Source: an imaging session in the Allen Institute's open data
# Somatostatin cells that take turns: pictures switch most of them on and turn a tenth down

When the screen in front of this mouse went blank, most somatostatin neurons in its visual cortex fell nearly silent, even though the animal kept running. Nine of the 91 recorded cells did the opposite. They were active on the blank screen, dipped whenever a picture appeared, and largely shut down when a film began. One genetic label thus covered two groups working opposite shifts.

The blank screen also exposed a local event. When the mouse stopped running, a third of the cells in one higher visual area burst together, while most of those in primary visual cortex barely moved. Much of that burst seems to come from the eyes rather than the legs.

## The cells and the experiment

Somatostatin (Sst) neurons are inhibitory cells that mainly target the dendrites of pyramidal neurons. Other work shows that their excitatory inputs strengthen with repeated firing, which suits them to sustained activity (Hayut et al. 2011, PMC3203067). They prefer strong stimuli, and they inhibit and are inhibited by VIP interneurons, which prefer weak ones (Millman et al. 2020, PMC7591255).

Here, Sst cells in one adult male mouse expressed the calcium indicator GCaMP6f and were imaged about 11 times a second. Forty-three lay in primary visual cortex (V1) and 48 in the lateromedial area (LM), at three depths in each, from about 150 to 320 µm. Activity is given as ΔF/F, the fractional rise in fluorescence above rest, with the glow of the surrounding tissue removed. A cell that looks silent may still fire sparse spikes.

For an hour, one of eight natural images flashed for 0.25 s every 0.75 s. The mouse could earn water by licking when the image changed, and about 4% of flashes were omitted. This was its third session with these images, so they were no longer new but far less practised than its training set. Five minutes of grey screen came before and after the task, followed by ten repeats of a 30-second film. The mouse ran for 81% of the task, in bouts broken by short stops.

## Nine cells work the opposite shift

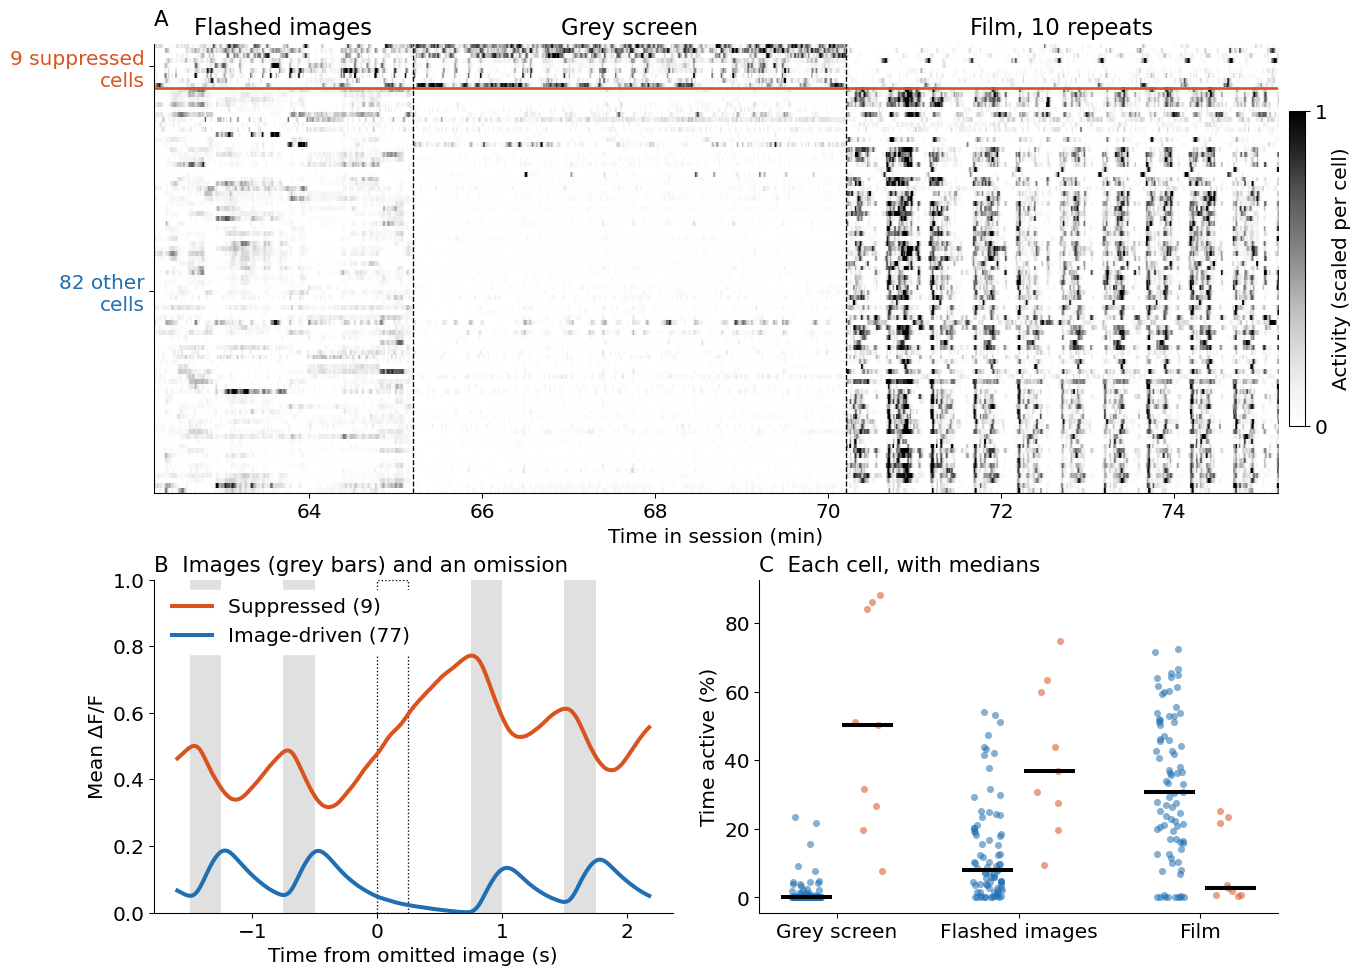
Flashed images excited 77 cells, suppressed nine and had little effect on five. The suppressed cells lost about 40% of their signal with each flash, reaching a low 0.3 to 0.5 s after onset. Nearly every image had this effect on every one of them. Three were in V1 and six in LM. All lay deeper than 200 µm, though too few shallow cells were sampled to make that a rule.

The response to flashes predicted what a cell did in the rest of the session (panels A and C). Counting a cell as active when its ΔF/F exceeded 0.25, the median suppressed cell was active for 50% of the time on the grey screen, 37% during the task and 3% during the film. For the other 82 cells the figures were 0.1%, 8% and 31%. On grey, the typical suppressed cell produced 15 calcium transients a minute, and the typical other cell one every several minutes. Four of the nine were active there for most of the time that the mouse ran, whereas four others, all in LM, were active mainly around its stops.

Flashes only dented the group's activity, but the handover at the start of the film was abrupt. Most of the nine dropped to less than a third of their level in the preceding five minutes. Running speed hardly differed between those periods (26 and 24 cm/s), nor did pupil diameter.

Only suppressed cells rose when an image was omitted (panel B). Five of the nine did so reliably, against none of the other 82. The climb began in the ordinary gap between flashes and continued until the next picture cut it off. Release from suppression is therefore a sufficient explanation, although several cells overshot their grey-screen average, which leaves room for a rebound or an expectation signal. VIP cells are known to behave this way with familiar images (Garrett et al. 2020, PMC7043888). These cells show a VIP-like pattern under an Sst label.

Visually driven inhibition probably suppresses them, but the evidence that it comes from the other Sst cells is mixed. Images that drove the majority harder did not suppress the minority more, and flash-to-flash fluctuations of cells in the two groups were almost unrelated (mean correlation −0.02). Yet during a stretch of film in which the majority went quiet, three suppressed cells came back strongly, active for half to two-thirds of that time, while the other six stayed low. Those three may have been released by their Sst neighbours, or by other inhibitory cells that lost their drive at the same moment.

Their identity is open. They could be an Sst subtype, but this mouse line also labels some fast-spiking interneurons: 6–10% of labelled cells in most areas and layers examined, though only about 3% in the upper layers of V1 (Hu et al. 2013, PMC3857604). Such cells could account for some or all of the nine.

## A group in LM bursts when the mouse stops and glances aside

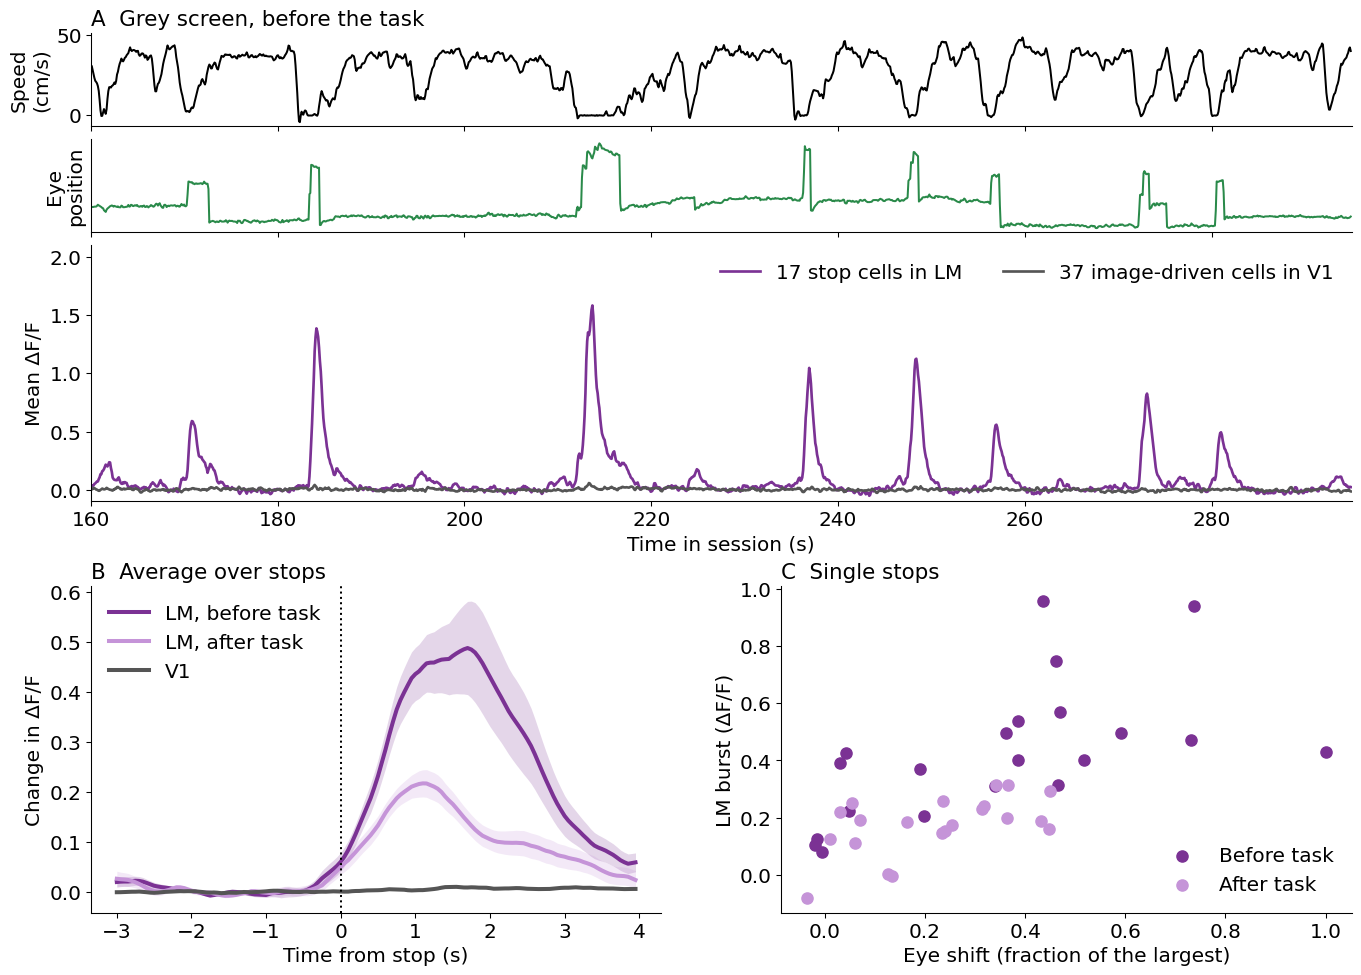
The mouse stopped 42 times in front of the grey screen. Seventeen of the 48 LM cells rose by more than 0.05 ΔF/F at these stops, against one of the 43 V1 cells. Twelve of the 17 were among the 25 cells of the deepest LM plane, at 292 µm. Their joint burst appeared on 39 stops, peaked at about 0.34 ΔF/F just over a second after the halt, and lasted about two seconds. On the grey screen these cells were tightly coupled, with a mean pairwise correlation of 0.51, against 0.04 among the remaining LM cells.

This was unexpected, because running usually raises Sst activity in V1 in front of a grey screen (Dipoppa et al. 2018, PMC5946730). Movement of the brain is an unlikely cause. Its sideways displacement peaked about a second before the burst, and the surrounding tissue brightened only about an eighth as much as the cells.

The eyes are a more serious rival. On 34 of the 42 stops the mouse also glanced sideways, and larger glances came with larger bursts (rank correlation 0.68, panel C), even allowing for the length of the stop. The group's 12 image-driven members barely responded on the eight stops without a clear glance, at 0.05 ΔF/F against 0.28 with one. Three of its four image-suppressed members also depended on the glance. Two gave nothing without it and peaked about 0.3 s after it, and the third gave less than half its usual response. Only one responded strongly either way.

Those four kept their response during the task, when the image-driven members largely lost theirs. Over some 400 stops there, the four averaged 0.39 ΔF/F with a glance and 0.09 without.

Most of the burst thus follows the glance rather than the halt. My guess is that a glance brings the edge of the monitor into the receptive fields of this patch of LM, giving the image-driven cells something to see. That fits less well for cells that pictures suppress, and a signal related to the eye movement itself could explain both. The difference between LM and V1 could reflect where each patch looks, and need not be a property of the areas. The burst's peak also shrank from about 0.5 before the task to 0.2 after it (panel B). Glances were smaller by then, but the burst was weaker even for glances of similar size.

The suppressed cells did not all behave alike at stops. Across both areas, five of the nine rose, including the three that depended on the glance, and three fell. Molecular subtypes of Sst cells are known to differ in whether they favour running or rest (Bugeon et al. 2022, PMC9279161), so even this minority may contain more than one kind of cell.

## The film reveals a range that the task barely uses

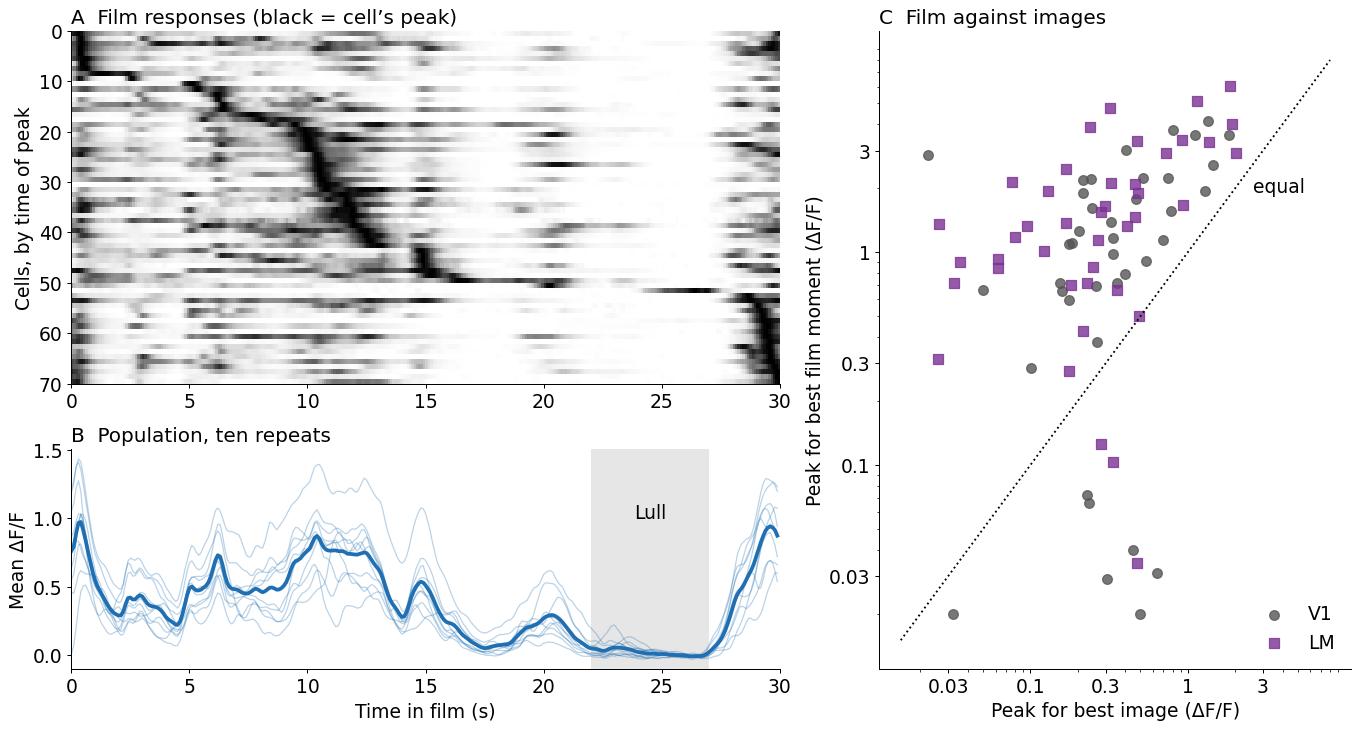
Of the 82 cells outside the suppressed group, 72 responded more to their best moment of film than to their best image, with both judged on held-out repeats. The median peaks were 1.29 and 0.30 ΔF/F (panel C). Ten cells that hardly answered any image, staying below 0.1, exceeded 0.5 in the film. One V1 cell went from 0.02 to 2.85. The task alone would have made these cells look nearly inactive.

Much of the difference has a plain explanation. Images filled only a third of the task, calcium accumulates during a long response, and a film offers more scenes to choose from. Mean activity was between three and four times higher in the film, close to what time on screen predicts. Single transients were twice as wide, 0.78 s against 0.39 s. Yet the steepest rise over 0.3 s was also larger in the film, twice as large in the average response and about 1.3 times in the largest single events. The film's advantage held whether the mouse ran or stood. Motion, or sustained input through strengthening synapses, may add real drive. The film came last, when the pupil was widest, so order and arousal cannot be fully separated from it.

Nine image-driven cells showed the reverse preference. Six of them had already faded late in the task, possibly through drift in focus. The other three still answered images but ignored the film.

Film responses were highly repeatable. Two single repeats correlated at a median of 0.78 in LM cells and 0.63 in V1 cells. Cells of the main population peaked at different moments, but they shared an envelope (panels A and B). At the busiest moment, 86% of the 70 most reliable cells were above a quarter of their own peak. From 22 to 27 s only 2% were, and mean activity fell to 0.02 ΔF/F, against 0.53 over the first 16 s. This lull came on every repeat, with no drop in running speed, and it was here that three of the suppressed cells came back.

So the main Sst population can fall nearly silent in both areas for seconds during continuous natural vision. A likely reason is that these cells pool local excitation and need a good deal of it to fire. The film frames were not available, so what the lull lacks visually is unknown.

## Image responses are selective, and the mouse saw more than its score shows

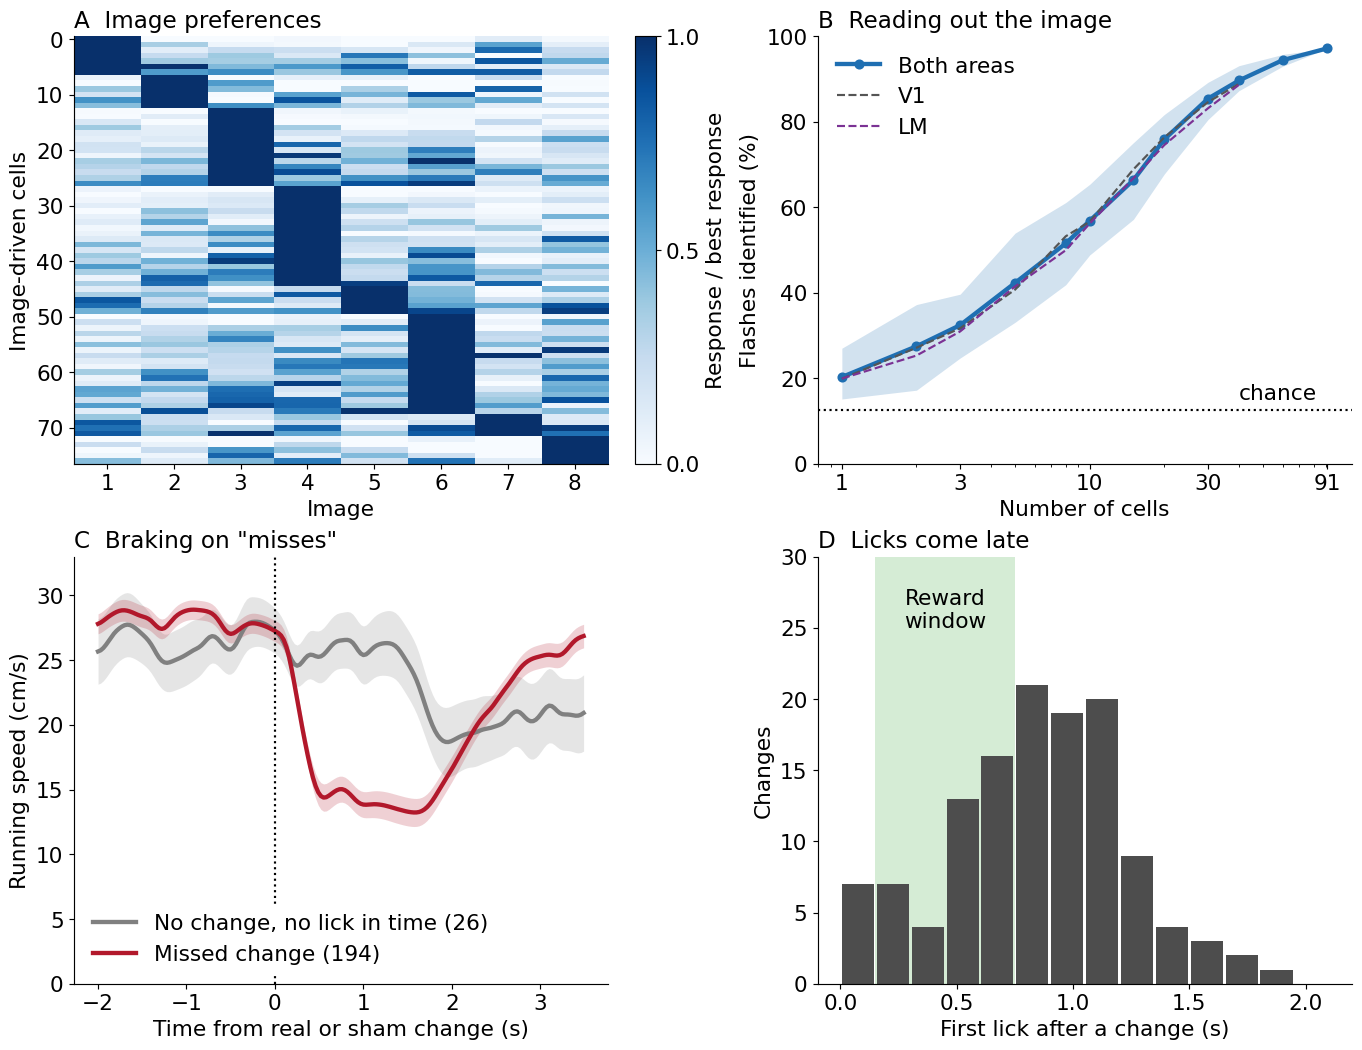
**Each cell has its own favourite pictures.** Image-driven cells reached half their peak 0.14 s after image onset and peaked at 0.28 s. The median cell gave some response to seven of the eight images but exceeded half its best response for only two (panel A). Twenty cells did so for just one. Preferences were very stable, correlating at 0.99 between separate halves of the data, while two cells in the same area had little in common (mean correlation 0.09). Single flashes were less dependable. A typical flash lifted 23% of the non-suppressed cells above their noise, and a cell's best image did so about half the time.

Together the cells identified the picture almost without fail (panel B). On held-out flashes, one random cell gave the right image 20% of the time, ten cells 57%, twenty 76%, forty 90% and all 91 cells 97%. Chance was 12.5%. V1 and LM did equally well cell for cell. A readout fitted to the first fifth of the task still scored 95% on the last fifth.

The surrounding tissue, presumably rich in Sst axons and dendrites, also identified the image (94%), but the cell bodies' preferences remained after its signal was removed. Each cell probably draws on a biased sample of excitatory neighbours. Different pictures thus recruit different sets of inhibitory cells, on top of any general rise in inhibition.

**Many missed changes were noticed.** By the task's rules the mouse performed at chance. It earned water on 44 of 238 changes (18%) and licked in time on 7 of 33 sham changes (21%). Its legs tell another story (panel C). On missed changes that found it running, it cut its speed by more than half in 95 of 176 cases (54%), against 1 of 24 comparable sham changes and about 15% of ordinary repeats. Braking began within about 0.2 s. Across all changes followed by a lick within two seconds, the lick came at a median of 0.87 s, after the reward window had closed at 0.75 s (panel D). The mouse often seems to have stopped first and licked second, too slowly to be paid.

Even real lapses did not reflect a loss of the picture from these cells. They identified the new image on all 81 changes that the mouse ran through without braking or licking.

Braking did depend on which image arrived, ranging from 28% to 100% of changes. Images that drove LM Sst cells hardest caused the least braking (rank correlation −0.83, measured during steady running; −0.57 in V1). It is tempting to think that Sst inhibition damps the salience of a change. But this rests on eight images, and for a given image the size of the LM response did not predict braking at all. Some property of the pictures may drive both effects.

## Repetition and running

**Adaptation roughly cancels out across the population.** During steady running, the median cell's response to a newly changed image was 1.04 times its response to later repeats of that image. Allowing for calcium left over from the previous flash gives 0.85, and firing inferred from the calcium gives about 1.2. None of these suggests a large population-wide change signal.

Individual cells did differ, and consistently so across separate halves of the trials (rank correlation 0.85). By both calcium measures, nine cells favoured the first presentation, typically by 1.8 times. Ten or so favoured the repeats, and their first response was only 0.56 of the later ones. The balance between tiring excitatory input and strengthening synapses may differ from cell to cell. A change of picture then alters which Sst cells are active more than how active they are overall.

**Running raises the gain, but explains little of the shared variability.** Responses to preferred images were a median of 1.5 times larger during running than during stops, and were larger in 57 of the 77 cells. The effect remained with the eyes centred (1.7 times) and with licking excluded (1.3 times). Image identification rose from 89% during stops to 99% during running. This agrees with earlier reports that locomotion enhances Sst activity during visual stimulation (Pakan et al. 2016, PMC5030095). Since most of these cells were nearly silent during running on grey, locomotion appears to amplify visual drive rather than supply a drive of its own.

From one repeat of an image to the next, pairs of cells fluctuated together only weakly. Their correlation averaged 0.08 within an area and 0.05 between areas, against zero for time-shifted data. Similarly tuned cells shared more (0.14) than dissimilar ones (0.05), whereas distance within a plane made no difference. Averaged over cells, the fluctuations of V1 and LM correlated at 0.49. Running, pupil, gaze, licking and brain motion together accounted for only about a fifth of the pairwise correlation. Shared excitatory input, organised by image preference and spanning both areas, is a plausible source of the rest.

## What this suggests about the circuit

In this one mouse, the main Sst population was almost off in front of a blank screen, selective when pictures appeared, amplified by running and strongest during parts of a film. A small and mixed second group stayed active when there was nothing to see. If both inhibit pyramidal cells, the onset of a picture does more than add inhibition: it shifts some of it from one set of cells to another. Whether the two sets have different targets, and whether the smaller one truly expresses somatostatin, are questions that this recording raises but cannot answer.

